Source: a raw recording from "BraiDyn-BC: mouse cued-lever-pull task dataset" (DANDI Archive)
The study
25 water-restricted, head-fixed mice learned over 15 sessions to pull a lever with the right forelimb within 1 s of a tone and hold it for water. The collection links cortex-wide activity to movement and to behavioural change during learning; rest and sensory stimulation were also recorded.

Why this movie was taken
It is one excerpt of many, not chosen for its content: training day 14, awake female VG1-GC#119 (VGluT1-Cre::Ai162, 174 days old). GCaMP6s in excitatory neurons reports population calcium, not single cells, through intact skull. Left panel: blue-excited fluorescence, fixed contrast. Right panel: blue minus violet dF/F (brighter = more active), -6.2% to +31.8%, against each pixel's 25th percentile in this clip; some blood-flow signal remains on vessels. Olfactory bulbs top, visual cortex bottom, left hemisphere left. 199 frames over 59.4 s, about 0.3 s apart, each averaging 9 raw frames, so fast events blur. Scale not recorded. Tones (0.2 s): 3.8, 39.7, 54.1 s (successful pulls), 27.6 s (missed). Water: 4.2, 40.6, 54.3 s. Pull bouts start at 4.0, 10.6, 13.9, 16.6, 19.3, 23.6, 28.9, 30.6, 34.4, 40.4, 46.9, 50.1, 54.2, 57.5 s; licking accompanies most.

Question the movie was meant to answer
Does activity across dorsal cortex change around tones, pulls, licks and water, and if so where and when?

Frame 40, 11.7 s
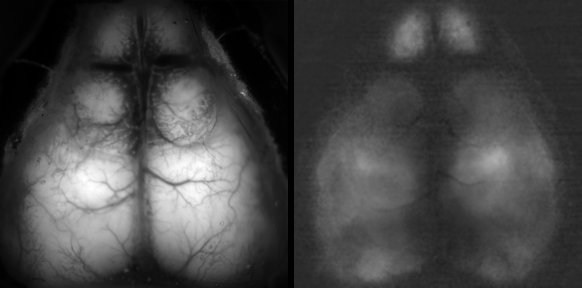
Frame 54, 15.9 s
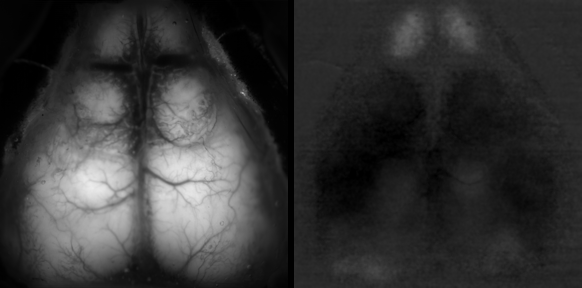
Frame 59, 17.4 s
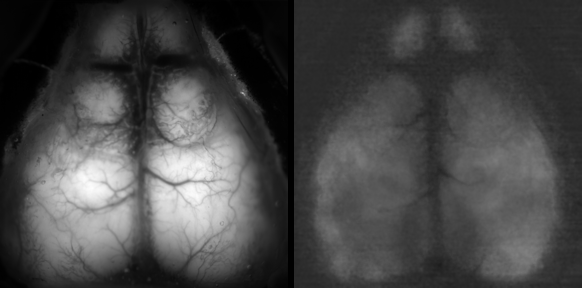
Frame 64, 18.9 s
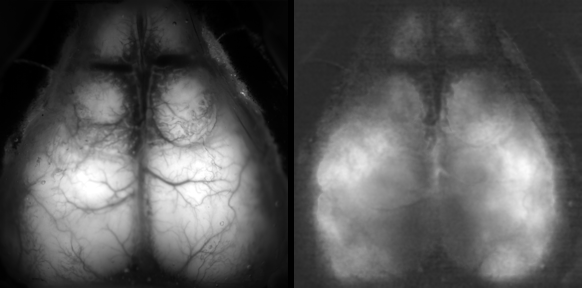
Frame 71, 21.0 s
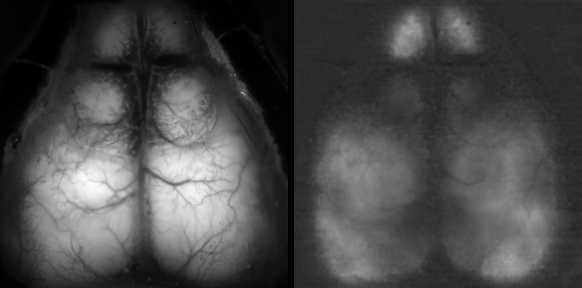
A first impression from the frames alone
The oval and its neighbouring focus activate separately, as if they were two body-part zones. Seen: at 11.7 and 15.0 s the anterolateral focus is the right-side peak and the oval is weaker. At 36.6 s the oval core glows alone, with no matching focus, while frontal and lateral cortex are below baseline. At 33.9 s the right-side low has a sharp core with posterior and anterolateral extensions, and at 42.3 s the active territory shows lobes on either side of a crossing vessel. Established: forelimb and hindlimb somatosensory zones are neighbours, with hindlimb more medial. Inference: the focus could be forelimb and the oval hindlimb, in which case the late oval activity would reflect hindlimb bracing or postural settling rather than the pulling arm. This would also help explain why the left hemisphere does not dominate.

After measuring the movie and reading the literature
Neighbouring limb-area patches sometimes differ in activity
In one mouse, two neighbouring patches of cortex near the expected forelimb and hindlimb touch areas mostly brighten together, and only briefly and rarely does one stay active while the other is quiet.

Two things stand against the headline, and come first. The body parts served by the two patches could not be tested, since this excerpt has no paw stimulation, limb tracking or atlas overlay. And the patches are not unusually independent: among 300 mirrored random pairs of points equally far apart, they fall at the 31st percentile for separation and the 20th for left-right agreement. They share most of their signal (r about 0.95), with no lag and a graded transition. One clearly on while the other is below zero occurs in only 2 of 199 frames on the right and 1 on the left, never on both sides together.

What is seen is narrower. In the frames named, the patches do differ. At 11.7 and 15.0 s the anterolateral focus exceeds the oval (right 18.0 against 10.7%, 9.7 against 5.8%), in both hemispheres. At 36.6 s the oval remains at 7.1% on the right and 2.8% on the left while the focus is near zero and frontal cortex is below baseline. Uncorrected fluorescence agrees and there is no image motion, so the correction did not make it. Averaging nine frames hides short lags, each pixel's own baseline affects the threshold counts, and the low at 33.9 s is clipped and crossed by a vessel. At vessel-registered positions, a strict oval-alone episode recurs on both sides in 1 of 2 other movies of this mouse, at rest, and in neither task movie. Similar territories in 3 of 3 other mice were judged by eye only.

Position is the best clue to identity. By an inferred scale, the oval is about 1.7 mm and the focus about 2.6 mm from the midline, the focus 0.7 mm further forward; published centres are 1.75 mm for hindlimb and 2.25 mm for forelimb, 1 mm apart front-to-back. Limb territories are likely; exactly forelimb and hindlimb is about even odds, with trunk or border cortex possible.

Hindlimb bracing is not supported: load was low at 36-38 s, and oval activity not shared with the focus is unrelated to load here. The oval exceeds the focus after 4 of 14 pulls here (shift test p 0.006, or 0.07 by amplitude) and 5 of 14 on day 8 (p 0.13, 0.14). It may be only a slower fall: both patches were equal at 36.0 s.

Separate limb zones, and hindlimb cortex co-varying with hindlimb movement, are published (PMC7332290, PMC7179949). What is left as new is small: brief oval-alone moments in one mouse.

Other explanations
1. Graded cortex-wide heterogeneity, where any two points 30 px apart differ this much (30-35%; can be true together with the limb location). For: both random-pair controls, no lag, smooth profile. Against: named frames show localised patches at the same positions on other days.
2. Different body parts: oval trunk or hindlimb/trunk/medial motor, focus at the forelimb border (about 25%). For: approximate position, lateral focus, wider lateral territory in frames 65-67. Against: order and oval laterality fit limbs.
3. Slow tail of a pull-related rise rather than separate oval activation at 36.6 s (about 35%). For: both zones were equal at 36.0 s (12.6/12.5) and only the fall differs. Oval half-decay is later on both sides in 5 of 10 bouts; right alone 8 of 10, left 6 of 10. Against: differences are mostly within about 0.2 s, large only in bouts at 34.4 and 46.9 s.
4. Blood-flow correction, motion, clipping or image processing (under 5% for 11.7 and 36.6 s). Against: raw blue agrees, no motion, at most 6% of ROI samples at the floor. It does affect the 33.9 s low. Each pixel's own 25th-percentile baseline shifts which zone counts as "below zero" and so the threshold counts, though not the different falls; 9-frame averaging hides lags under about 0.3 s; the one-minute excerpt limits counts. Skull and tissue scatter would blur a true border and raise shared signal.

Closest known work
Nearest: PMC7332290 (opened, passages): head-fixed mice, GCaMP6 wide-field, separate forelimb and hindlimb ROIs; hindlimb-cortex signal co-varies with hindlimb movement in a licking task. Same: limb zones in a task not about the hindlimb. Differs: tracks the movement, no within-bout dissociation in the passages read. Left as new: only brief oval-alone moments in one mouse.
PMC7179949 (opened, passages): factorisation keeps upper- and lower-limb components separate though correlated; bilateral forelimb-area modulation at lever grab.
PMC10097678 (opened): forelimb proprioception activates forelimb S1 and medial M1; coordinates used here. Stimulus-driven.
PMC6814845 (opened): forelimb and hindlimb stimulation give separate primary responses that spread, with a secondary response in the other hemisphere. Voltage dye, evoked by stimulation.
PMC9671502 (opened): lever-pull task; pooled somatosensory-limb cortex generally most informative of upcoming pulls.
PMC13609482 (opened): hindlimb cortex as a distinct feedback ROI.
PMC12307678 (source, opened): see above.

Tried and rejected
Pair as unusually independent or unusually mirror-symmetric (rejected by random-pair controls). Strict alternation of the two zones (1 frame each way on the right, none bilateral here). Fixed oval lag after pulls (lag 0 s; 5 of 10 bouts later on both sides). Oval above focus as a reliable post-pull signature (4 of 14 and 5 of 14 pulls; p 0.006 or 0.07 here, 0.13 or 0.14 on day 8). Oval excess as a load signal: against bracing in the task; at rest focus minus oval falls with load (-0.60, -0.82), which would favour it, but the oval signal not shared with the focus correlates only 0.16 and 0.23. Vessel or correction artefact and motion. My first right-panel crop began 3 px early; raw-blue values were recomputed with the correct offset and agree.

